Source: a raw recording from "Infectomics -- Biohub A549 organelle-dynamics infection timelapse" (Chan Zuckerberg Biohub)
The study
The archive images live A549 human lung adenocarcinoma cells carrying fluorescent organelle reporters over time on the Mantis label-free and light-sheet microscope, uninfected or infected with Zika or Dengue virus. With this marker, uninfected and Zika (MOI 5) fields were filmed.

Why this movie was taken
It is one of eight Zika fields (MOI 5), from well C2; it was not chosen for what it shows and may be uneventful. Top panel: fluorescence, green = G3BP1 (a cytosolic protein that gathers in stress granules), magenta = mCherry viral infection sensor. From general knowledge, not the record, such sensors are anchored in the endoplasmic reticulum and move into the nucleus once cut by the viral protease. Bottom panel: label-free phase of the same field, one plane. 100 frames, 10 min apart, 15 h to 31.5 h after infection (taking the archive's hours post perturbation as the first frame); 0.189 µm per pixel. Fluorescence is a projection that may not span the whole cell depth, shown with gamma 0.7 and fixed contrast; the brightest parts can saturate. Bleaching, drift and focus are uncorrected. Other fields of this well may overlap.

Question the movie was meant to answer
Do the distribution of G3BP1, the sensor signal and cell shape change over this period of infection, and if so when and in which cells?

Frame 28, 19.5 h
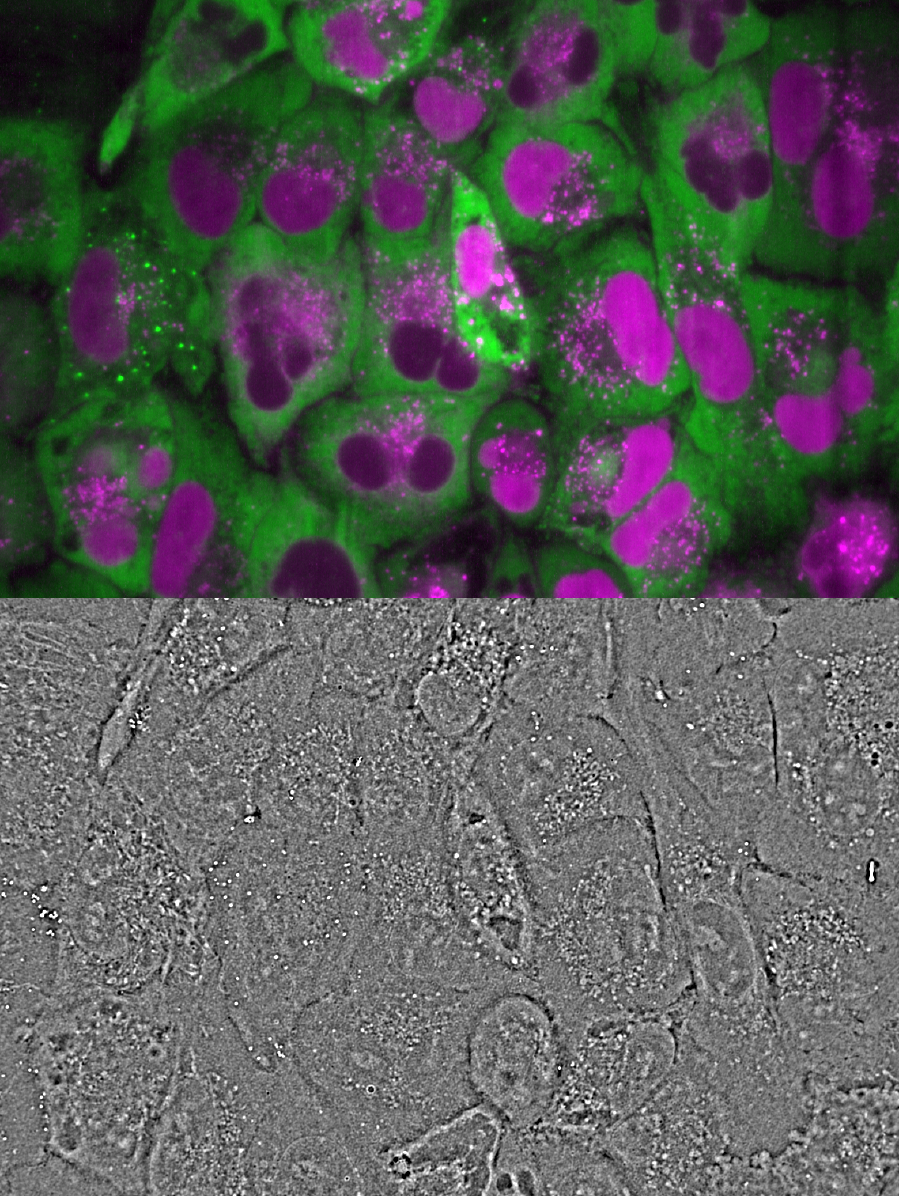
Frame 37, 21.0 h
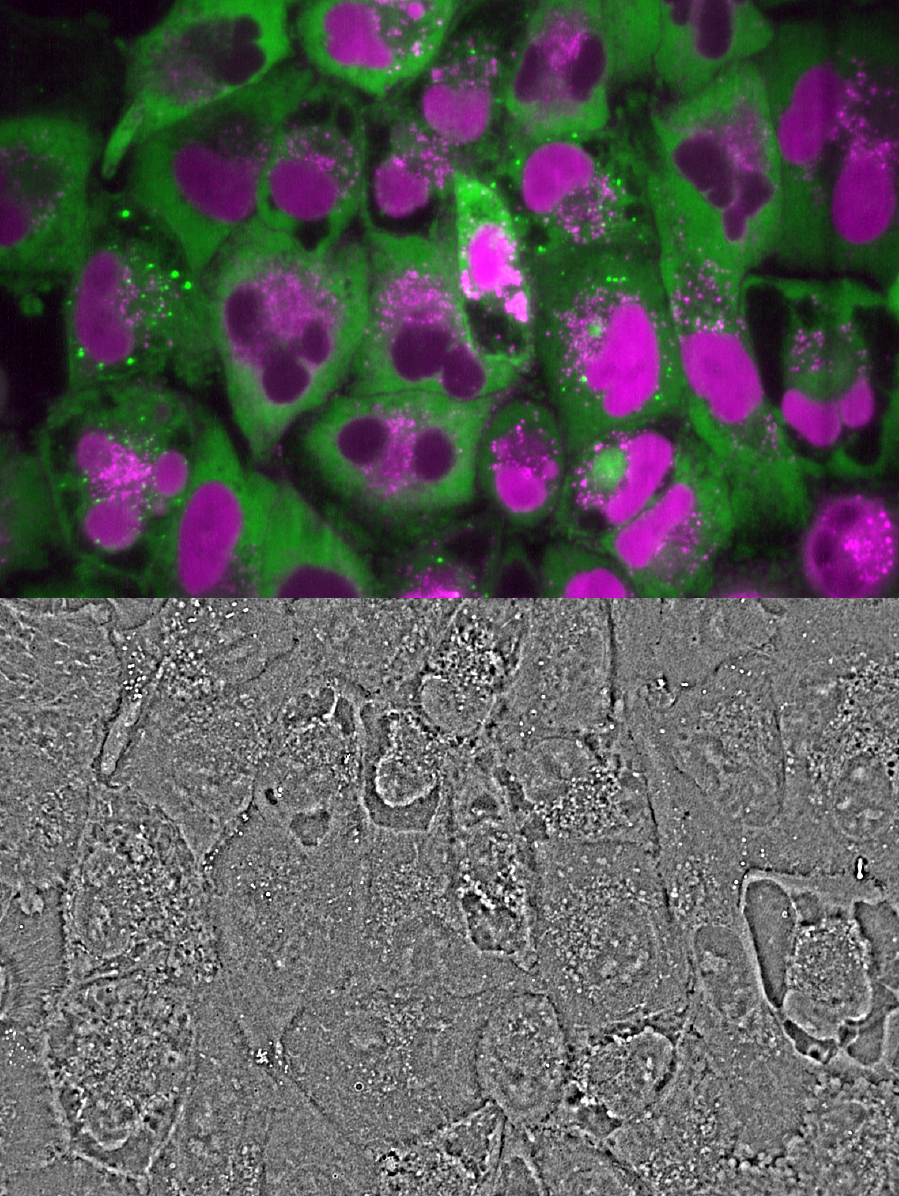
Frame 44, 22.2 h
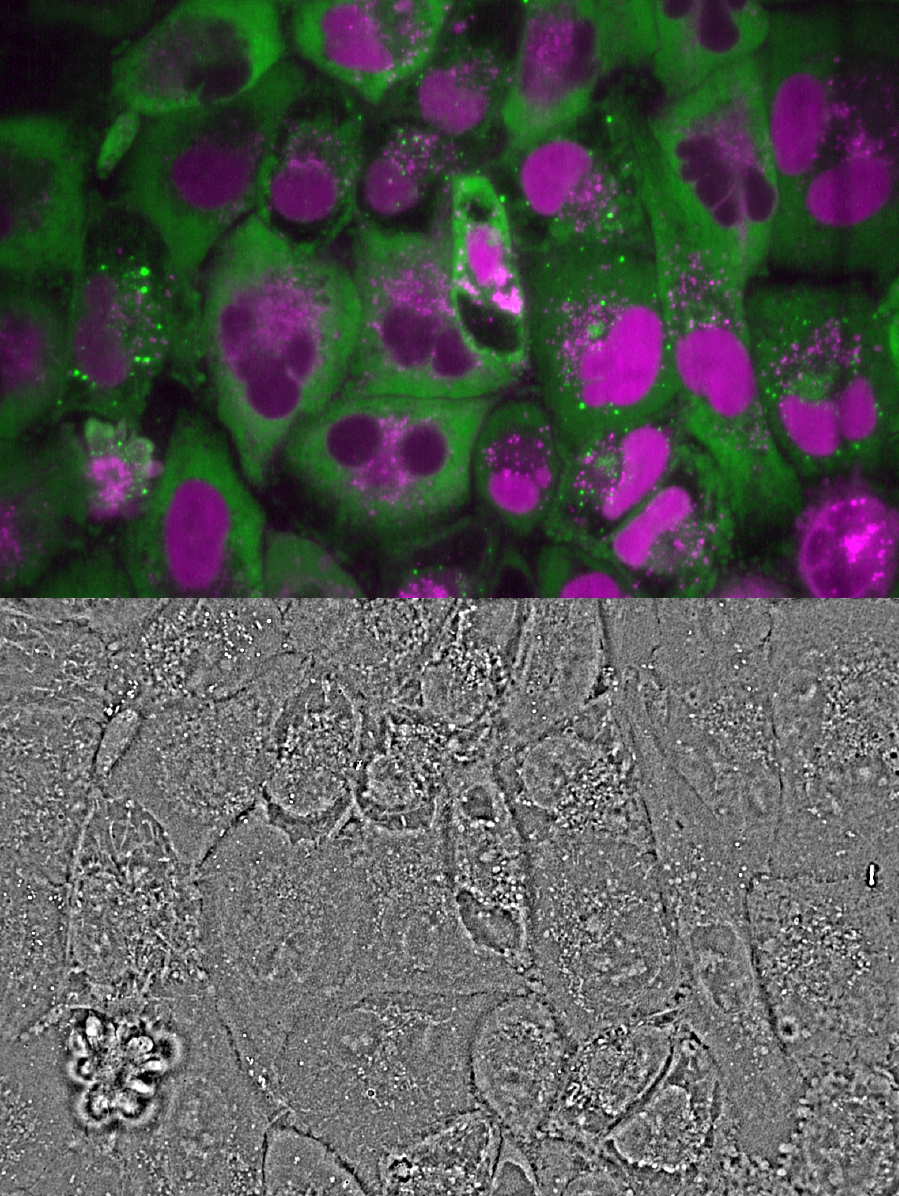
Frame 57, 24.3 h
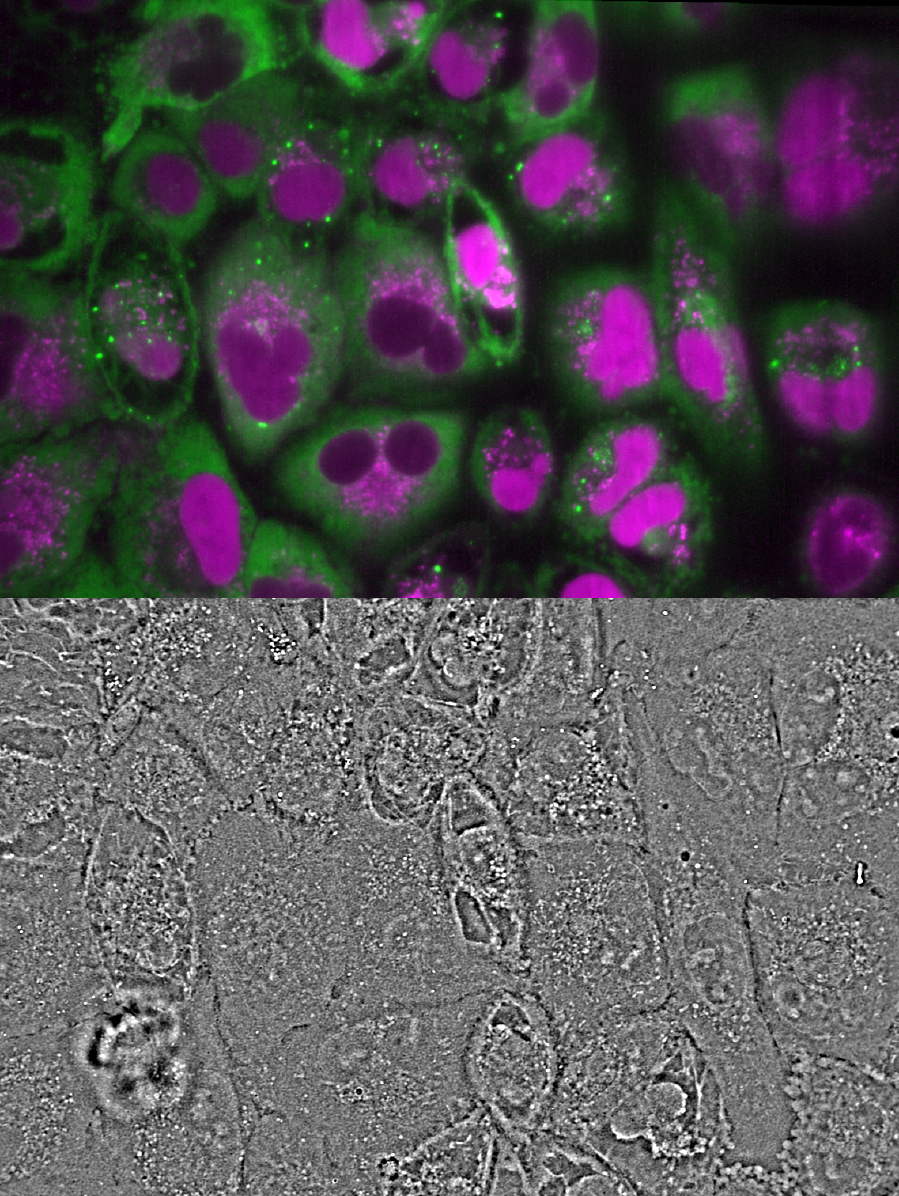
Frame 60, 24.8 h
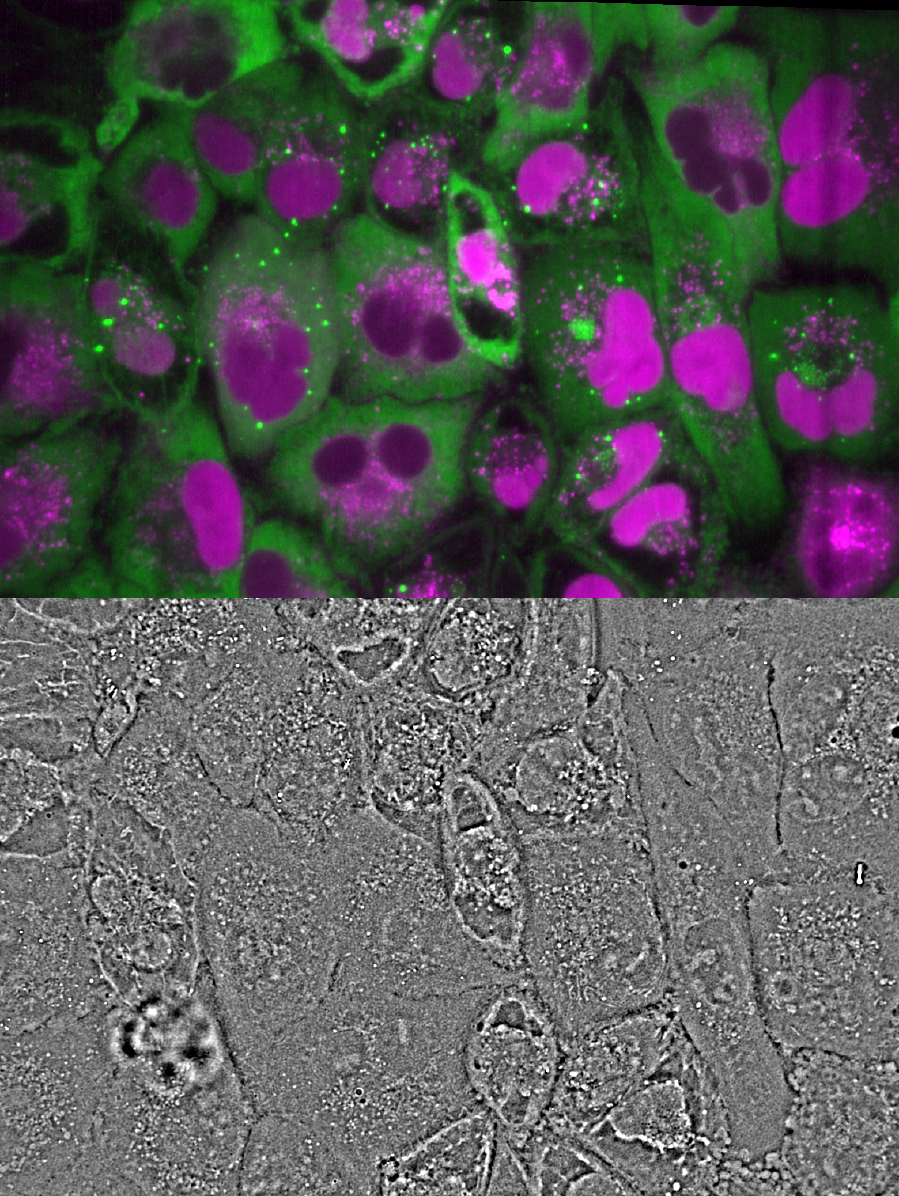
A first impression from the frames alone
G3BP1 foci tend to appear as vacuoles shrink or break up, as if recovery from swelling triggers condensation. Seen: in the right-edge cell, foci appear as the huge lumens collapse (about 21.7 h). In the lower-left and upper-central cells, foci appear (20.5-21.0 h) as large cavities break into smaller ones. The left-edge core gains foci (about 28.2 h) as its crescent begins to refill, and the spindle gains foci (29.7-30.2 h) as its cavity shrinks. The notes treat foci and vacuoles as separable, with no fixed order. The order may look tighter if foci onset is compared with the start of shrinkage rather than the start of swelling. Inference: fluid or ion return, ER retrieval or an ER stress kinase could switch translation off at that point. Exceptions: the first responder and the cell right of the spindle form foci without clear prior vacuoles, so this would be one of at least two routes.

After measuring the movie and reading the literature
Stress-granule spots sometimes appear as vacuoles recede
In hand-picked Zika-infected lung cells with large cavities, cavity area was lower just after spots of the stress-granule protein G3BP1 appeared in 10 of 14, but only 7 of 14 were past their cavity peak by then, and two other cells made spots with almost no cavities, so shrinkage is a frequent companion and not shown to be a trigger.

Against the claim first. Among 14 hand-outlined vacuolated cells in three Zika movies, lucent area peaked before G3BP1 foci onset in 7 and after it in 7, the even spread the first reader said would refute the idea. An automatic unselected alignment was not significant (28 events, P 0.066). Two further cells formed foci with almost no cavities, and one rounded cell kept a crescent without obvious foci. No causal test was possible.

What is seen is narrower. Foci are genuine and appear in different cells at different frames. In many the change is one frame (spindle 0 to 19; left-centre cell 2 to 46), but in others counts build gradually. Of the five cells the first reader named, three fit: the right-edge cell, whose cavities peak at 0.28 and are falling when bright foci appear; the spindle; and the left-edge crescent cell, judged by eye. The lower-left cell fits weakly and the upper-central cell does not. A further cell, central-right, gains foci in the frame its crescent starts to grey. The first responder does have an earlier cavity, which looks broken up at onset, but its measured area rises.

Averaged over the 14 cells, lucent area was lower just after onset than just before (10 of 14, mean -0.033, Wilcoxon P 0.049; random-onset P 0.0006). Only 8 fell by 0.03 or more, and one of those regrew. Cells and onsets were chosen by hand with the cavities in view, cells in a well are not independent, and nothing was corrected for multiple tests.

The images could create part of this. Fluorescence is a projection that may miss cell depth, so a cavity leaving the sampled depth would look smaller. The lucent threshold scales with cytosol level, which falls around onset in some cells, and that alone would reduce lucent area. Phase, a single plane, supports real recession in the right-edge and central-right cells; I did not check it elsewhere.

My reading is that vacuolation and condensation are separable parts of late infection stress, with a delay from about 0.5 to 10 h and recession a frequent companion. A shared signal is inference; translation, eIF2-alpha and vacuole membrane were not imaged. Neither process was seen in five frames of one uninfected field, apart from a late bright pair.

The record has no paper. The nearest paper opened, PMC6613768, concerns Zika and granule proteins; the searches found no passage on vacuoles. Only the single-cell timing remains new, and it is mixed. Blind scoring of all eight fields would decide.

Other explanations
1. Coincidence of two transient processes: vacuoles rise and fall, so an event soon after their start lies near a peak. For: 7/7 split of peaks; automatic P 0.066; hand selection. Against: 10/14 fall, within-window P 0.0006. About 25%.
2. Recovery triggers condensation (first reader), as one of several routes. For: A, F, I and the left-edge crescent cell recede at or just before onset. Against: 2 cells with no appreciable cavities; measured rise after onset in D, R1, G, K; regrowth in J. It cannot be the only route; cause untested. About 12%.
3. Translation stop (with condensation) makes vacuoles recede. For: granules usually mark translation arrest (established knowledge). Against: recession starts before bright foci in A, E and I; cavities grow in K and regrow in J. Untested. About 10%.
4. Measurement effect: the lucent threshold is a fraction of cytosol level, and that level falls in some cells around onset (F 16 to 11), which would shrink lucent area artificially; 2D projection adds to this. Against: visible cavity loss in A in fluorescence and phase and weakening crescent edge in F in phase. As the main cause of the association about 5%.
5. Foci merely easier to see after refilling. Against: G, I, C, H jump in cytosol already visible. Not excluded for A, E, K, L, whose counts rise gradually. About 3% overall.

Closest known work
Only paper opened: PMC6613768 (passages; abstract). Same: Zika infection and stress-granule proteins; it reports that ZIKV disrupts arsenite-induced granules and redistributes granule proteins. Differs: immunofluorescence and confocal by its abstract; the word searches returned no passage on vacuoles or live imaging.
Not opened: PMC10830107 (abstract): G3BP1 condenses untranslated flaviviral RNA, more so when initiation is limited; no vacuole timing in the abstract. PMC7697661 (abstract): TEM of numerous vacuoles in Zika-infected neural progenitors; no granules. PMC7508361 (truncated abstract): Zika in myoblasts. PMC11581322 (abstract): transient vacuolization with BK polyomavirus. PMC7861526 (truncated abstract): Usutu virus, ER stress, granules. Amorim 2017 (reference-list title only): Zika inhibits eIF2-alpha-dependent granule assembly.
Left as new: only the single-cell timing of G3BP1 foci against vacuole area, and that timing is mixed.

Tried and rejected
First spot detector counted noise in dark areas and was replaced. First polygon run used loose thresholds and counted strands between lumens. Automatic alignment did not support the claim at P<0.05; kept as a negative result of limited power. Falling mean green looked like dilution but bleaching, thickness and projection cannot be separated, so not used. Needed and not run: blind outlining and onset scoring of every vacuolated cell in all eight Zika fields; the same measurement in controls; phase-based vacuole area; a per-cell check that the falling cytosol level does not produce the lucent drop. No tool calls remained. Needed and impossible here: vacuole and translation markers, ISRIB or kinase loss, 3D volumes.

